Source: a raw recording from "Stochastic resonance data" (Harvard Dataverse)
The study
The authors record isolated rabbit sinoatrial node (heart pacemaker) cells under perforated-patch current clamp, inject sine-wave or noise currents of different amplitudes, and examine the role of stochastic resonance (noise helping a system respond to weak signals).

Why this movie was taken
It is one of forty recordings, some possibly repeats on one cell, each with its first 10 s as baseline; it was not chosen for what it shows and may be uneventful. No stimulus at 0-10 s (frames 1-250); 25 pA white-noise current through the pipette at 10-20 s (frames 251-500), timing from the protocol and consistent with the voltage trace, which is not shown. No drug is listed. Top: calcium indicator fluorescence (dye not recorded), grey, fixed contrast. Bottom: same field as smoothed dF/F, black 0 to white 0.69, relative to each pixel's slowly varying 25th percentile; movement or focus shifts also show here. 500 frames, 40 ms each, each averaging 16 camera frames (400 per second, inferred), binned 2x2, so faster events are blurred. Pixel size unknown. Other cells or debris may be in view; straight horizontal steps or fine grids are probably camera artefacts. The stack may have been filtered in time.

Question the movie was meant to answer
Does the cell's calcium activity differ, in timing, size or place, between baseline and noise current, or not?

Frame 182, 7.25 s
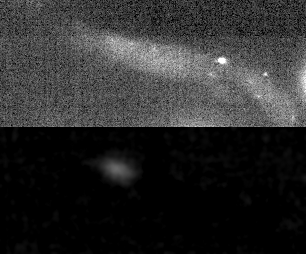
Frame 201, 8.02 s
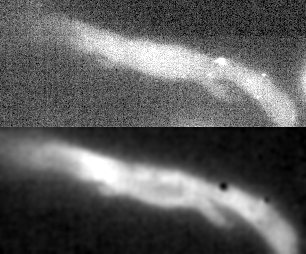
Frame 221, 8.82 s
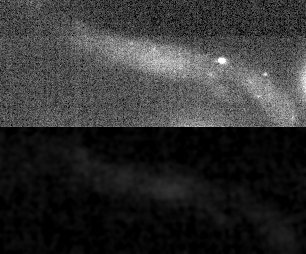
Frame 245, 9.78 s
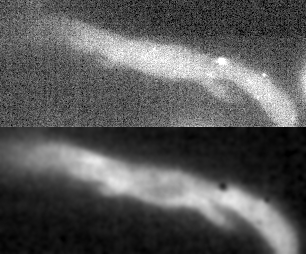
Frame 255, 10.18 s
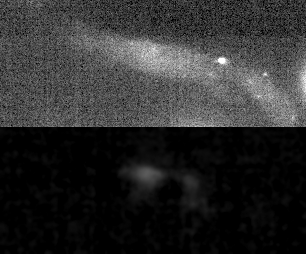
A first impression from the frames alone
A few calcium release sites are reused many beats apart, in both periods. The notes stress that local release changes place from beat to beat. The close-ups suggest a limited repertoire. The compact patches at 7.25, 9.70, 17.68 and 18.28 s fall at almost the same spot between the oval and the far end. Patches at 6.09, 10.18 and 17.72 s share a spot on the oval's far-end border. Small patches at 12.55, 13.71 and 17.68 s share a spot on the narrow-stretch side. Recurrence up to about 11 s apart suggests fixed ryanodine receptor clusters with high open probability or favourable coupling, chosen in varying order. Noise current does not visibly redirect release to new places. The match is by eye from selected frames.

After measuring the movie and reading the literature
Pacemaker cell reuses favourite calcium release sites
In one beating rabbit pacemaker cell, the small calcium releases before each beat return to the same places more often than chance, and 21 of 25 releases during injected noise current fell where releases had already been seen before it.

Before each beat a pacemaker cell releases calcium from its internal store in small patches. The first reader thought these return to a few places in both periods and that noise does not redirect them. The first part holds. The second cannot be tested here: a comparison of places between periods would detect a change in only 23% of simulated cases even if every noise event had moved.

The named patches agree in position to about 4-7 px. Because they were chosen by eye, I detected all early onsets blindly: 48 in 33 beats. Pairs from different beats within 5 px numbered 77, against 17.9 for a smooth density of the same broad shape, and 21 of 25 noise-period events fell within 6 px of a baseline event, against 10.9. Sliding events along the cell within their lane gave 50 pairs, so geometry explains much of the count but not all. About four sites hold 28 of 48 onsets; the busiest took part in 12 of 33 beats. This is preference, not a closed set.

Could processing have made it? Each frame averages 16 camera frames and the panel is smoothed; that widens patches but should not make places repeat (inference). A diffuse rise with the cell's own peak-frame texture plus noise gave no detections. A flat threshold, near-silent frames, and removal of events beside a camera step kept the result. Drift is at most 0.15 px. The excerpt was not selected: all 500 frames were used.

Against: an early negative-peak control clustered. Cleaned, it is at chance in 638, 615 and 604 but not in 637, where some of the excess is therefore bias. In 604 half the events lie by a seam, and its near-silent subset shows no pairs in 6 events. In 586 the apparent repeats lie at a camera step and are withdrawn. Beat-to-beat reuse thus repeats in 3 of 4 other movies, and reuse across periods in 2 of 4.

The cause is untested. Patches are 14-32 px wide and may hold many receptor clusters. Large clusters as hubs are proposed for rabbit pacemaker cells, but ventricular recurring sites rarely overlie large clusters. Store load or membrane coupling would fit equally.

The source paper, in the passages read, does not discuss recurring places. The phenomenon is known: guinea-pig work relies on locations of preferred release over several cycles, and detection software for these cells displays hot spots. What remains is a test against chance and the reuse of baseline sites under noise, a modest addition.

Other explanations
1. Low-F0 pixels inflate dF/F (~3%). Against: patches are present in absolute dF; sites lie at F0 percentiles 0.32-0.80 of the body, the busiest at 0.80 (11, 25).
2. Fixed optical texture on a diffuse rise (~3%). Against: 0 surrogate detections in each of four movies (33); decay maxima lie a median 14.8 px from events (20). Caution: in 637, 35% of decay maxima lie within 5 px of events.
3. Geometry alone: narrow cell, release-poor oval (probable nucleus) (~10% as sole cause, likely a contributor). For: several sites rim the oval. Against: axial jitter rejected, but it explains much of the raw count (50 of 77 at +-12 px). Jitter was run in 638 only.
4. Detection noise or camera seam (~2%). Against: seam removal (35); cleaned negative-peak control is null in 638 (12 against 10.2, p=0.33), 615 and 604. Caution: it is not null in 637 (66 against 44.1, p=0.006), so part of 637's excess is bias, though its real excess is larger (340 against 99.9). The first, uncleaned 638 control was also above chance (21 against 11.6).
5. Short-term memory (a site re-fires because it just fired): consecutive reuse 11 against 8.3, p=0.17 (25), power not tested, so not excluded. Reuse after many beats needs a longer-lived cause.
6. Local store load, NCX or L-type channel coupling rather than receptor clusters (~35%): not distinguishable here.

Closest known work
Nearest: PMC5612473 (opened, passages), guinea-pig SAN cells: not every location makes LCRs, and line scans must follow 'specific locations of LCR preferable activity over several cycles'. Same phenomenon; no test against chance or noise current in the passages read.
PMC5500000 (opened, passages), rabbit and guinea-pig SAN cells: 2D detection program with a 'Hot spots' display, 'locations of predominant LCR occurrences'. Same phenomenon and similar method.
PMC3695077 (opened, passages), rabbit: LCRs in diverse locations, variable timing; recurrence of place not quantified there.
PMC11592670 (opened, passages), rabbit: large receptor clusters proposed as hubs. Mechanism only.
PMC10205181 (opened, passages), rat ventricular cells: recurring spark sites rarely overlie the larger clusters. A caution against the simple cluster reading.
PMC13178966 (search abstract only): receptor imaging in rabbit SAN cells.
Left as new: a test against chance, and reuse of baseline sites during injected noise current in 3 of 4 firing-cell movies examined (638, 637, 615).

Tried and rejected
- 'Noise does not redirect release': dropped, test without power (33).
- 586 as support: dropped, camera seam (34).
- First negative-peak control was above chance in all movies (20); after removing peaks that follow a positive event it is null in 638, 615 and 604 but not 637 (33).
- Detection without gain normalisation gave the same answer (14).
- Low F0, texture, drift, per-pixel noise scaling and seam as sole cause (4, 11, 25, 33, 35).
- Literature searches (9, 16, 17, 22, 23, 27, 31) found no paper on release-site recurrence under noise current.

